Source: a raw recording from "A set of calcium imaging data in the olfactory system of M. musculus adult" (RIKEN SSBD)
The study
In vivo two-photon GCaMP imaging of the adult mouse olfactory system, from sensory neurons to mitral/tufted cells. The collection compares activity during nasal airflow (natural breathing, artificial sniffing or continuous flow) and during odors at several dilutions.

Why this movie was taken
It is one trial of a guaiacol/acetophenone series with periodic or continuous airflow; another trial has the same caption. Inferred from labels: mitral/tufted cell dendrites in glomeruli, acetophenone 1:100, and one artificial sniff per 0.6 s. GCaMP variant is not recorded. Both panels show the same 509 x 24 µm strip, about 0.66 µm per displayed pixel. Top: fluorescence in gray. Bottom: dF/F against the mean of 47-52 s, blurred: black no change, red +30%, yellow +80%, white +150% or more, blue -25%, cyan -50%. There are 207 frames, 0.106 s apart, each the mean of 3 scans, covering 47.0 to 68.8 s of a 76 s recording. Odor times are not recorded; onset near 54 s is inferred from other trials, and the end is unknown. No motion or bleaching correction; detector offset not subtracted, so percentages are approximate. No structure is labelled.

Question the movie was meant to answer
Does fluorescence change along the strip around the odor period under periodic airflow, where, in which direction, and with what timing?

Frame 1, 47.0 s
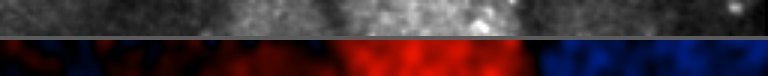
This strip crosses the glomerular layer of the olfactory bulb, where the axons of sensory neurons sharing one receptor type converge on the apical dendrite tufts of mitral and tufted cells. Receptor input releases glutamate onto these tufts, while periglomerular and short-axon cells inhibit them and the sensory terminals. Calcium entering through glutamate receptors and voltage-gated channels brightens GCaMP, which therefore reports dendritic activity indirectly and more slowly than spikes. Sensory neurons also respond to airflow itself, probably through mechanosensitivity; in other work airflow alone activated receptor axons in about half of glomeruli [PMC13116878]. Each artificial sniff may therefore drive some glomeruli before any odor arrives. The experiment asks how acetophenone changes that airflow-paced activity.

Now, about 7 s before the inferred onset, the dendrites are already unevenly active. A bright domain roughly 115 µm wide, a plausible single glomerulus bounded by dimmer gaps, sits about 20-25% above its own pre-odor mean across its width, as expected if tufts sharing one input rise together. The neighbouring territory on its brighter-spotted flank is slightly below its mean, and the opposite flank is near baseline. This could reflect different sniff phases, spontaneous activity or lateral inhibition; one frame cannot separate these, or exclude a small tissue shift.

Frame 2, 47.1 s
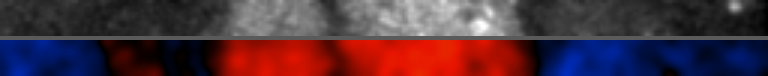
A second group of tufts has joined the active glomerulus. The territory next to it, across the dim gap and about 70 µm wide, climbs from roughly 5% above its mean to about 25% within one 0.1 s frame, while the first domain peaks at about the same level. The flank near baseline in the first frame therefore contains its own, probably separate, glomerulus. Its near-uniform rise suggests a shared burst of receptor input depolarising many tufts together and letting calcium in.

The lag behind the first domain fits glomeruli reaching peak at different phases of one 0.6 s artificial sniff, but a single rise cannot show sniff-locking. Boundaries and bright spots hold their places, which argues against a sideways shift, though not a change in focal depth.

Farther out on the same side, tufts slip about 10% below their mean, while the opposite flank stays below its own. Falling calcium after an earlier sniff or lateral inhibition could explain this.

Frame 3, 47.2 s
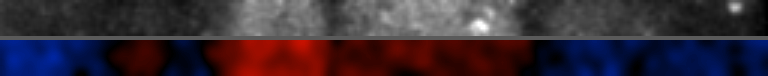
The first glomerulus is now shutting down while its neighbour stays active. Tufts across the larger, bright-spotted domain fall together from about 25% to just under 10% above their mean in 0.1 s. Those across the dim gap slip only from about 25% to just under 20%. The domain that was high first is also the first to fall, which strengthens the idea of two separate glomeruli with offset timing. Sniff-locking still needs repeated cycles.

The tufts are probably losing receptor drive as the airflow pulse ends, perhaps helped by periglomerular inhibition, while calcium is extruded and buffered. The drop looks quick for GCaMP, but zero here is a mean that probably includes earlier activity peaks, so the tufts may still be well above their true resting level.

A focal shift should dim both neighbours, so the selective fall makes that explanation less likely. The outer flanks stay mostly below their means.

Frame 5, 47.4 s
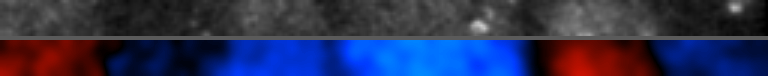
The two glomeruli that were active have gone quiet while others switch on, so the tuft groups are peaking at different times. Tufts in the first, bright-spotted glomerulus fall from just under 10% above their mean to about 30% below it. Those in the neighbour across the dim gap drop from just under 20% above to about 20% below, trailing by less than one 0.1 s frame. Receptor drive is probably fading and calcium being cleared. Because the mean includes active periods, these negative values may be the trough of an airflow cycle rather than inhibition below rest.

Meanwhile, a territory about 75 µm wide on the bright-spotted flank climbs from below its mean to about 15% above, mostly within 0.1 s. Tufts at the opposite end of the strip rise over two frames to about 13%. These opposite changes argue against bleaching or a uniform focal shift. They fit later sniff phases, or release from lateral inhibition as the central glomeruli quieten; repetition every 0.6 s would favour sniff-locking.

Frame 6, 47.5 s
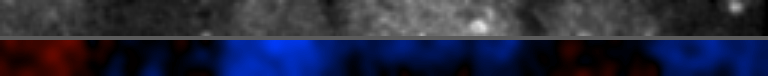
The bright-spotted glomerulus is coming out of its trough: its tufts climb together from about 30% below their mean to roughly 5% below within one frame. Its neighbour across the dim gap lifts only slightly, from about 20% to 17% below, so the glomerulus that rose and fell first is now also first to recover. This supports a repeating order between the two, and a next peak about 0.6 s after the first would fit a new artificial sniff. Renewed receptor glutamate is probably reopening calcium entry in the tufts. So brief a trough also looks more like a cycle phase than sustained inhibition.

Meanwhile, tufts on the bright-spotted flank drop from about 15% above their mean to near it. Those at the opposite end remain raised, though weaker, near 7%. The flank's fall could reflect a later sniff phase ending or lateral inhibition from the recovering glomerulus. Pulsation tilting the tissue through focus could also reverse this quickly, and only a uniform shift is excluded so far, but bright landmarks hold their positions and give tilt no support.

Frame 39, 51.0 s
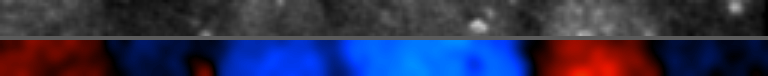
The tufts are still cycling in the order seen at the start, which makes airflow-locked drive the best explanation. The bright-spotted glomerulus climbs first, reaching about 25% above its mean. Its neighbour across the dim gap peaks just under 20% and stays high roughly one frame longer. As both fall, tufts on the bright-spotted flank rise to about 20%, and those at the opposite end to just over 10%, about half a cycle away from the bright-spotted peak. This nearly reproduces the pattern at 47.4 s, 3.6 s or six sniff periods earlier. Tufts beyond the neighbour barely take part, varying only a few percent.

Each air pulse probably excites sensory neurons, whose glutamate admits calcium into the tufts before clearance takes over. Receptor sensitivity, arrival time or local inhibition could set each glomerulus's phase. Regular return favours sniff phases over spontaneous activity, and in companion trials with steady airflow the same tufts barely fluctuate before odor. An isolated bright spot keeps nearly steady brightness, arguing against focal movement. No sustained shift yet suggests an odor response.

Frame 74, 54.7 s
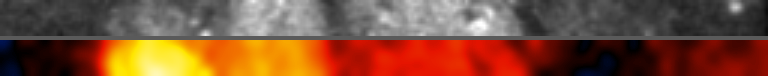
An odor response has probably begun, because a glomerulus that barely took part in the airflow cycle is now the most strongly activated. Its tufts, about 75 µm wide and beyond the neighbour glomerulus, lay within a few percent of their mean. They rose to about 10% in the last frame, then to roughly 80%, and 100% at their core, within 0.1 s. The neighbour reaches about 60%, more than twice its earlier peaks, while the bright-spotted glomerulus reaches its usual 25-30%.

Acetophenone probably binds receptors feeding the first two, adding glutamate and calcium entry to airflow drive. The fast step suggests odor arriving with one sniff. Their order also changes: both began rising while the bright-spotted tufts were still about 20% below their mean, whereas previously those led and the neighbour should have been entering its own trough. Odor-driven input may therefore arrive earlier in the cycle.

The bright-spotted flank's preceding late peak was weaker, possibly through lateral inhibition or ordinary variability. The isolated bright spot barely changes, arguing against a focal shift. Recurrence over following sniffs would confirm the response.

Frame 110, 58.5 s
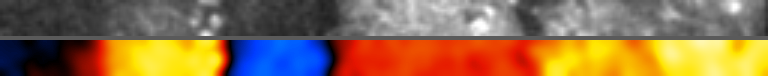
The odor response has swept along the strip and then changed sign in one glomerulus. Within the first odor sniff the bright-spotted flank and its outer edge jump to about 100% above their means near 55.0 s, and the opposite end to about 65% near 55.2 s. The neighbour's sniff peaks shrink step by step, from 60% through about 50, 25 and 10%, to 15-20% below its mean, with troughs near 35% below. It still pulses, weakly and just ahead of the bright-spotted tufts, so drive persists while its level sinks. Inhibition of its tufts by periglomerular and short-axon cells is probable; receptor adaptation or depolarization block are alternatives.

The tufts beyond it also weaken, from core peaks near 150% to about 90%, probably by adaptation, while a few small round bodies at their shared border, probably cell bodies, brighten over the first sniffs. The flank still peaks at 70-80%, now only about 0.13 s after the bright-spotted glomerulus instead of half a cycle away. At its outer edge calcium no longer returns to its mean, perhaps because strong input outpaces clearance. The opposite end peaks near 40%.

The bright-spotted glomerulus now peaks near 45% rather than 25%, with little change in its troughs, so odor probably adds to its airflow drive. Stable landmarks argue against movement.

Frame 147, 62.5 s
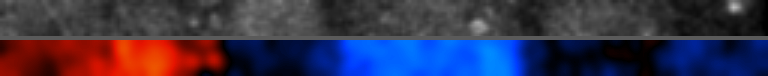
The strong odor excitation stops abruptly near 60.6 s, probably because acetophenone delivery ends, but the tufts have not returned to their pre-odor state. Every group undershoots, and the outer edge loses its raised calcium over about 0.6 s. The neighbour, already suppressed, lies flat about 45% below its mean near 61 s, even though the glomeruli around it have quietened. That argues against inhibition kept up moment by moment by active neighbours, and favours adapted receptors or longer-lasting inhibition.

Airflow pulses then return with new timing. The neighbour climbs from about 45% below its mean to near it by 62.4 s, but now about half a cycle (0.3 s) away from the bright-spotted glomerulus; through the odor it had kept its early phase. Tufts beyond it also switch phase, and their core pulses between near its mean and 40-50% from the first cycles after the odor, although airflow barely moved it before. Early-sniff inhibition, or loss of early receptor input leaving a later drive, could explain both shifts.

On the bright-spotted flank, odor peaks of 70-80% shrink to about the mean, below their pre-odor height, and the outer edge stays 5-10% below. The bright-spotted glomerulus keeps its phase, but its peaks fall below its mean at first and recover only to about 15%, so its airflow response is briefly reduced too. Uniform bleaching cannot explain the altered phases.

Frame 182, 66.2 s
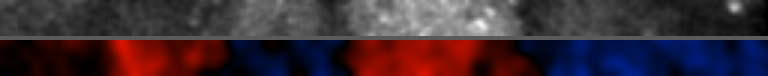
The odor's after-effects are fading unevenly: the neighbour glomerulus regains and briefly exceeds its airflow response, but not its timing. Its peaks climb sniff by sniff from near its mean to about 30% by 65 s, above its pre-odor 20% or so, then ease to about 20%, with troughs near 30% below. Suppression of its peak drive has probably lifted. Yet its tufts still peak as the bright-spotted tufts bottom out, so strength and phase recover separately. A lingering loss of early-sniff receptor input, or inhibition early in each sniff, could explain this. They peak together with the still-raised tufts beyond them, which weakens, without excluding, the idea that those tufts are suppressing them.

The tufts beyond cycle between about 5% and 35%, and their border with the neighbour, which had lagged behind the core, catches up. Because they pulse with the airflow, an altered response to airflow fits better than residual odor alone. The opposite end keeps its pre-odor phase, with peaks of 15-20%. The bright-spotted flank recovers from below its mean to just above it at peak, still short of its earlier height, consistent with lasting receptor adaptation or inhibition. The bright-spotted glomerulus climbs back from about 15-20% to 24% at peak, almost its pre-odor level.

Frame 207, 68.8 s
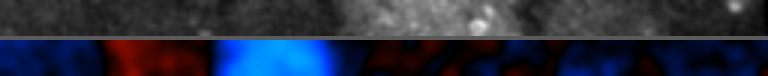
By the end of the clip, about 14 s after the inferred odor onset, airflow still paces the glomeruli, but the odor's mark persists. The neighbour glomerulus loses ground: its successive peaks decline from about 20% above its mean to about 10%, then to 5-7% below it, while its troughs deepen to about 37% below, near where its tufts now sit. The steady decline over several sniffs looks more like a second, slow waning of its drive than random sniff-to-sniff variation, and a repeat trial shows it too. It still peaks as the bright-spotted tufts bottom out, so the altered phase persists, consistent with weakened early-sniff receptor input or inhibition early in each sniff.

The bright-spotted glomerulus now swings from about 30% below to 27% above its mean, its pre-odor range, so bleaching cannot explain the neighbour's decline. Tufts beyond the neighbour remain raised, cycling at roughly 5-30% with slowly shrinking peaks, while the bright-spotted flank recovers part of its late peak, to about 10% once, without holding it. Lasting changes in receptor sensitivity or local inhibition are probable, but fluorescence alone cannot separate them.

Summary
Receptor neurons release glutamate onto mitral/tufted dendrites in each glomerulus. The resulting calcium entry brightens GCaMP, while local interneurons probably shape its strength and timing. From 47 to 54.5 s the bright-spotted glomerulus and its neighbour rose and fell every 0.6 s, about 0.05 s apart. The bright-spotted flank and the opposite end peaked about half a cycle away, so airflow probably drives each group at its own phase.

At about 54.6 s the tufts beyond the neighbour, almost unmodulated before, jumped to roughly 100% above their mean. They pulsed through about ten weakening cycles until about 60.6 s. The flank and opposite end joined within 0.5 s. The neighbour rose to 60%, then sank sniff by sniff until it was suppressed. The bright-spotted glomerulus kept its rhythm, but its peaks rose from about 25% to 45%.

Excitation ended abruptly, which suggests that odor delivery stopped then. The flank stayed blunted, the bright-spotted peaks dipped and recovered, and the neighbour and the tufts beyond it pulsed at a new phase, as they still did at 68.8 s.

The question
The movie mostly answers this. Fluorescence clearly changes, and differently by place: abrupt excitation beyond the neighbour from about 54.6 to 60.6 s, rise then suppression in the neighbour, strong rises on the flank, smaller ones at the opposite end and in the bright-spotted glomerulus, all paced every 0.6 s. The kymograph samples the edge of the tufts beyond the neighbour nearer that glomerulus. The 47.4 and 51.0 s frames show the airflow pattern, 54.7 and 58.5 s the odor response, and 62.5 to 68.8 s the after-effects.

Stable landmarks and opposite changes argue against movement or bleaching. A repeat trial gives the same sequence, phases included. With steady airflow the pre-odor rhythm is absent, which supports airflow pacing. A guaiacol trial with steady airflow does not suppress the neighbour for seconds after odor, so that effect is probably odor-specific. Without recorded odor times or a no-odor trial, acetophenone remains the probable cause, and latency to odor cannot be measured. Percentages are approximate.

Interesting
1. The tufts beyond the neighbour barely followed airflow before odor, but afterwards pulsed with it for the rest of the clip. The core pulsed at 40-50% from the first cycles after odor, while its border stayed near or below its mean for about 1.5 s. In steady airflow the pulses are absent and the core stays only about 10% raised, so an altered airflow response fits better than residual odor alone. Whether receptors or local circuit changed is uncertain. Stopping airflow after odor, and imaging receptor terminals, would help.

2. The neighbour kept its early phase throughout the odor and shifted by about half a cycle only after it ended. Under steady airflow it stays about 37% below its mean for 8 s after odor, while the surrounding glomeruli are quiet. Ongoing inhibition from active neighbours therefore fits poorly; receptor adaptation or long-lasting inhibition fits better. In other work, adaptation to prolonged odor was traced to the periphery [PMC4585128], whereas suppression of these tufts during odor did not need presynaptic inhibition of receptor terminals [PMC8578712]. I am fairly sure of the shift, but not of its mechanism. Glutamate imaging on the tufts, with and without GABA receptor blockers, could separate them.

3. The bright-spotted glomerulus looks nearly indifferent to odor because airflow already drives it. In steady airflow it pulses to about 100% above its mean during acetophenone, reaching similar absolute brightness. Its receptor is therefore probably sensitive to the odor, unless odor delivery itself pulses the airflow. A blank delivery would test this.

